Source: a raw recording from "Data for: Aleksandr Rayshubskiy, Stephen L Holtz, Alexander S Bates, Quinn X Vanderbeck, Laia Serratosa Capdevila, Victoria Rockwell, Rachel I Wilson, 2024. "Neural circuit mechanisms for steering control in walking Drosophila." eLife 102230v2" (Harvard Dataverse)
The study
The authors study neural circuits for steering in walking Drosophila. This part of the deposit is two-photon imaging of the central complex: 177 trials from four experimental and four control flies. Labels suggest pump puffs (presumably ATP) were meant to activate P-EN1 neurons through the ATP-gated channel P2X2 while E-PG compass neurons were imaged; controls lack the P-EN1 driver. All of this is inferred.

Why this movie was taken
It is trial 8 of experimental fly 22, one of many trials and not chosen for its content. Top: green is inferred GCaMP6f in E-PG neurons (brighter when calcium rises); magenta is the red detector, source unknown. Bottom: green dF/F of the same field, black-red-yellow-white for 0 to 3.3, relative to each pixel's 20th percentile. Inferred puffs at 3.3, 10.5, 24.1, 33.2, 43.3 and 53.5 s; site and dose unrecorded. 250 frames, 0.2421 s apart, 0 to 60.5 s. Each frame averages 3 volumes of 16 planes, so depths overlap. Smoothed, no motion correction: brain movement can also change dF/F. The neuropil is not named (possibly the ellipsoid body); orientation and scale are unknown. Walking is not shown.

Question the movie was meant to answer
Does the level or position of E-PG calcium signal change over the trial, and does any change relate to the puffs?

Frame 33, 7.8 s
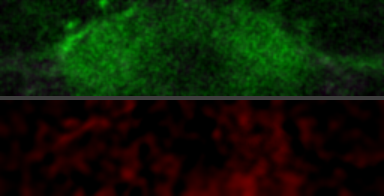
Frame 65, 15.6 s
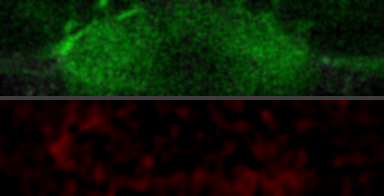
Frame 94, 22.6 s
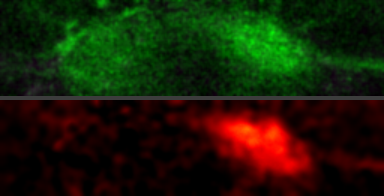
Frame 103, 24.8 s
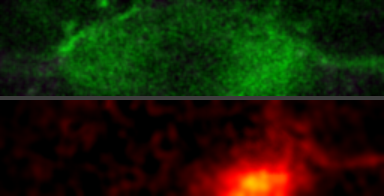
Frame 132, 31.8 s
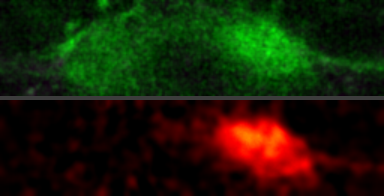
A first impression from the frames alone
Puffs bring E-PG activity to one place from different starting positions. Frames and notes: after every puff, calcium rises low in the narrower lobe and peaks within about 0.9 s. The starting point was the upper part of that lobe, the broader lobe's lower inner side, or the bridge. Established: P-EN1 input normally offsets the bump, so a uniform push should give end points that vary with the start. Inference: ATP may reach a local P-EN1 subset that sets a destination, so the perturbation acts more like a forced heading than an angular velocity signal. The field edge hides the true end point.

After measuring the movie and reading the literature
Puffs send compass activity to one fixed spot
In a fly's brain compass, all six puffs meant to activate turning-signal cells were followed by activity at nearly the same spot on the ring, a tendency the authors already state in their methods and that is clearest in a second fly.

E-PG neurons hold the fly's heading as a patch of activity on a ring, and P-EN1 neurons normally push that patch round as the fly turns. The first reader saw that puffs meant to activate P-EN1 brought the patch to one place, as if setting a heading and not adding a turn.

The test that matters, landing place against starting place, did not settle this in the movie itself. All six puffs did raise the low right lobe, by 0.79-1.92 dF/F against at most 0.39 away from puffs, peaking 0.49-0.69 s after the pulse (frames). But five of the six starts were close together, and those five fit a fixed push (error 9 degrees) as well as a fixed destination (11 degrees). Only one puff, from the dimmest start, separates the two. The lower ring is also cropped.

Fly 17 does separate them. All 10 puffs, in two trials, ended at 30-46 degrees although starts were spread round the ring; a destination predicts landing to 5 degrees, a push to 71. With only the five clearest starts the errors are 6 and 22. Fly 19 gave 2 puffs, both ending near 60 degrees. Altogether 18 of 18 puffs in three experimental flies exceeded every non-puff value, and 0 of 14 puffs in one control fly passed the 95th percentile. That control fly also showed spontaneous activity near the same sector, and one trial a faint average rise there, so a wider control sample would be better.

Averaging of three volumes and 16 planes could turn a fast sweep into an apparent jump, but could not create a puff-locked rise. Nor is it made by the dF/F division, since linearised green shows it, and static structure stays in place on average.

Seen: puff-locked activity at a repeatable place within each fly. Inferred: that a fixed pipette excites a local group of P-EN1 cells feeding one sector. Untested: which cells, and whether moving the pipette moves the landing place. Against a simple overwriting account, fly 22's response grew with the earlier patch, and after puff 5 the peak was lower than before.

The source paper (PMC12279373) already says the bump tended to jump to the same location in every trial, and that puffs were timed to make large jumps; this may explain the clustered starts. A modelling paper summarises local stimulation setting bump position (PMC9286743). What is left is a modest measurement in three flies, decisive in one.

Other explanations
1. Fixed angular push. Fly 17: about 0.03, rejected in 10 of 10 puffs and in 5 of 5 with clear starts. Fly 22: about 0.15; equally good for 5 of 6 puffs, against it only the dim-start puff 2 and the source text. Fly 19: 2 puffs, shifts of 129 and -163 deg, too few to decide.
2. Effect of ATP or pressure without P-EN1 expression: about 0.03. 0 of 14 control puffs exceed the 95th percentile and the paper reports rare jumps. Against my reading: one control fly only; it often shows spontaneous activity near the same screen sector (22-52 deg), fly01_trial20 has a faint rise there in the puff average, and one of its gains comes near the cut-off (0.44 against 0.48).
3. Brain motion, focus or dF/F scaling: about 0.01. The rise survives in linearised green and static structure stays in place on average.
4. Coincidental drift of the bump: below 0.01; 18 of 18 puffs exceed all non-puff values.
5. Puff-evoked real turn: about 0.03. Walking is not shown, so untested; varied fly 17 starts reaching one place do not fit one stereotyped turn.

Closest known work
PMC12279373 (opened, source, nearest): same preparation and same tendency stated in words. Left as new: only a measured landing-against-start test in three flies, clear in one.
PMC9286743 (opened, passages): ring-attractor model reproducing Kim et al. 2017, where local optogenetic stimulation made the bump jump to the stimulated place; shifts for near targets, jumps beyond about 90 deg. Differs: head-direction cells driven directly for 2 s, and the bump persists.
PMC5529380 (opened, passages): model where one-sided bridge input rotates the bump, the contrasting push case.
PMC10881397 (opened, passages): ATP/P2X2 at the bridge, but in PFL2 cells and about turning.
Green et al. 2019, the stimulation procedure cited by the source, was not found or opened. Two ids tried from memory (PMC6320684, PMC7688015) are not in the open collection.

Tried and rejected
Duplicate frames, saturation, motion and dF/F division: not the cause. An earlier statement of mine, that the clear-start subset of fly 17 could not reject a push, used only the shift's R (0.92); leave-one-out error favours a destination in 5 of 5. The same test in fly 22 came out undecided without puff 2. Red channel as ATP dye marker: changes tiny and inconsistent, not used. Jump against sweep: sectors show target growth with old-bump fading, undecidable with time averaging. Searches 14, 15, 18, 23, 24 and 31 gave no closer open experimental paper. First script failed on imports and another on syntax.

